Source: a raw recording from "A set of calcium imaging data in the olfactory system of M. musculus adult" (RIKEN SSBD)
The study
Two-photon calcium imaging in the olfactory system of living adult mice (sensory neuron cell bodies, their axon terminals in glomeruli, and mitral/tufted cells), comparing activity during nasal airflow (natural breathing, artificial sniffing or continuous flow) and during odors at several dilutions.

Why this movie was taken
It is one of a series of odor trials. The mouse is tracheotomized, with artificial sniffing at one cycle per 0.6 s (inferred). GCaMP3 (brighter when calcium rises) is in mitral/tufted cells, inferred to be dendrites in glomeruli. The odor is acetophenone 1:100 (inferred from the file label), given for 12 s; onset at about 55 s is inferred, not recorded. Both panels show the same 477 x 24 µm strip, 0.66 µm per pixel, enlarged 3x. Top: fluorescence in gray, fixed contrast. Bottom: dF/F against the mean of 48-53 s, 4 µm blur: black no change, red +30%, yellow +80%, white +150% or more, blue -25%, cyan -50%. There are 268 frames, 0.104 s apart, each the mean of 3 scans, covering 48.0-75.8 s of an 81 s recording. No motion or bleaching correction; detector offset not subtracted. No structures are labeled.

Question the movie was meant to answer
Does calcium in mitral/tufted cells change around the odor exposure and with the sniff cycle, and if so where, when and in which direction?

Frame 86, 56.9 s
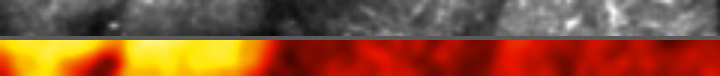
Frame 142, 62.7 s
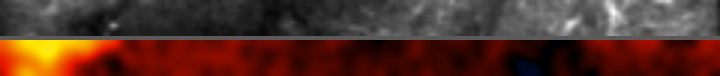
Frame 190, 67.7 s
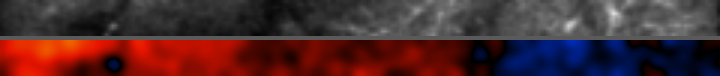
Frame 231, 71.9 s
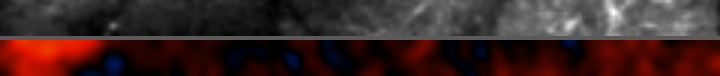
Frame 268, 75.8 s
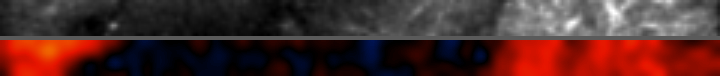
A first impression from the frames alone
Sniff responses are about three times larger after the odor and stay large while the other odor response decays. Seen: peaks were near 10% above baseline before odor but reach 25-30% at 71.0, 73.4 and 75.8 s, which fall at nearly the same sniff phase. Over the same period the dim-end pulses decline from 55-75% peaks to 35-50%. Late in the odor this glomerulus had almost returned to its clean-air range, so the gain appears after the odor rather than persisting through it. Inference: the divergence argues against a simple shared residual-odor tail. Release from periglomerular inhibition, recovery of adapted sensory terminals at low residual odor, or rebound excitability are candidates. An airflow-responsive glomerulus that carries a short memory of a past odor would be notable.

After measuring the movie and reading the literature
Sniff pulses grow in one glomerulus after odor
In 4 of 4 trials with one odor (acetophenone) in one imaged field, a bright glomerular region that pulses with every sniff of clean air pulsed about 1.5 to 1.8 times more strongly in the last seconds recorded after the odor than before it, while a nearby odor-driven region faded; whether leftover odor or a short memory of the odor causes this was not testable.

The tests that would name a cause are a blank valve trial, measured odor washout and imaging of sensory axons in the same glomerulus. None was available, so the cause is open. What can be said is what the pixels show, in four trials of one odor in one field.

The bright territory at the right of the strip pulses with each sniff before acetophenone arrives. After the odor it pulses more strongly in 4 of 4 trials. In the main movie the left half's displayed peak goes from 0.080 before to 0.086 late in the odor and 0.286 at the end. The threefold figure counts peaks above the mean baseline. The pulse itself grows about 1.5-1.8 fold, because the floor also rises.

The territory is not uniform. The left half is back at its clean-air pulse size late in the odor in 4 of 4 trials and then gains. The right half is already enlarged 1.25-1.32 fold during the odor and gains little more. By the end, 100 of 102 left tiles and 147 of 156 right tiles exceed 1.2 times their pre-odor amplitude, and the gain stops at the border. Frame averaging, display scaling, saturation and motion do not explain this.

The left half also diverges from the dim end: its peaks rise while the dim peaks fall, in 4 of 4 trials. This excludes a tail that every region follows in proportion. It does not exclude leftover odor acting on neurons recovering from adaptation.

For leftover odor: the dim end stays sniff-driven, the bright gain builds as the dim end resumes after a one-sniff gap, and left-half timing relative to the right, which needs no clock, is 16-21 degrees before and only 6-7 at the end in 4 of 4. Against it: the divergence, the gap, and on a fitted and uncertain clock both the right half's return to clean-air timing and the dim end's loss of odor timing.

For a bulbar after-effect: the nearest paper opened reports mouse bulb activity after odor that is anticorrelated with activity during it, and proposes release from inhibition (PMC13066794). Off responses in mitral/tufted glomerular signals are also known (PMC8474650). No passage read describes growing clean-air sniff pulses, but the probable source paper could not be read and may plot these traces.

I hold residual odor with recovery at about 45% and a bulbar after-effect at about 35%. The enhancement is reproducible, smaller and less uniform than first described, and not yet evidence of memory.

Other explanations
1. Bulbar after-effect, including release from odor-evoked inhibition, raising the gain of ordinary sniff input (about 35%). FOR: points e, f and g; an offset bump in the middle-dim region; published OFF responses. AGAINST: left-half timing relative to the right is still shifted; nothing separates it from sensory input.
2. Peripheral change in airflow sensitivity of sensory neurons without odor (about 10%). Untested: no axon movie.
3. Larger airflow after the valve switches (about 6%). FOR: abrupt disturbance at offset; clean-air phase of the right half. AGAINST: the middle region's sniff amplitude is near its pre-odor level; the pre-odor valve state should be the same (inference). No flow record.
4. Motion, focus, bleaching or display processing (about 2%). AGAINST: small sniff-locked shift, sharp border, 4 of 4 repeats, gray and color panels agree.
5. A slowly cleared odor metabolite (about 2%). Conversion of acetophenone by CYP1a2 is reported in PMC5579037 (abstract only). Untested.

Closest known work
NEAREST OPENED: PMC13066794 (passages), post-odor dynamics in mouse bulb and locust antennal lobe. Same: bulb activity persists in changed form after odor, with OFF activity anticorrelated with ON activity and release from inhibition proposed. Differs: ON and OFF ensembles nearly mutually exclusive; passages read do not describe growth of clean-air sniff pulses. Left as possibly new: the sniff-by-sniff gain, split between two halves of one bright territory, while a nearby odor response decays.

PMC8474650 (passages): 28 of 500 mitral/tufted glomerular measurements show on and off responses; complex dynamics not seen in input. No paced sniff gain in the passages.

PMC8059884 (passages): inhalation-linked glutamate input, some increases returning slowly after offset. Supports an input-side tail.

PMC4585128 (passages): 30 s of odor reduces later responses for minutes, attributed to peripheral adaptation; opposite sign.

PMC13116878 (passages): airflow-dependent basal glomerular activity; cites Iwata 2017.

PMC6397952 (passages): some mitral/tufted cells respond to concentration decrements.

Patterson et al. 2013 ('odor afterimage'): citation only, in a check.

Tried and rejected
Display or processing origin: decoded color panel and linearized gray panel agree. Averaging 3 scans leaves about 6 samples per sniff; it can blunt peaks and make single-frame peaks vary, but acts equally before and after, and sinusoid fits give the same gain. Black-level subtraction in the gray panel inflates dF/F, especially at the dim end, but cannot create a pre/post ratio within the bright region; detector offset shrinks displayed dF/F. The strip samples only part of each territory, so whether 'left' and 'right' are one glomerulus or two is not known. The excerpt ends at 75.8 s, so duration is unknown. Motion: see a check. Whole-field brightening: rejected, middle regions do not follow.

Inconclusive: absolute phase, because the clock is fitted (pre-odor 1.674-1.679 Hz against 1.671 overall). Phase relative to the middle region is too noisy. Dim-to-right phase after odor (32-45 deg) is nearer late odor (32-38) than pre (16-24), but dim pre-odor pulses are weak, and on the fitted clock the dim end moves away from odor timing.

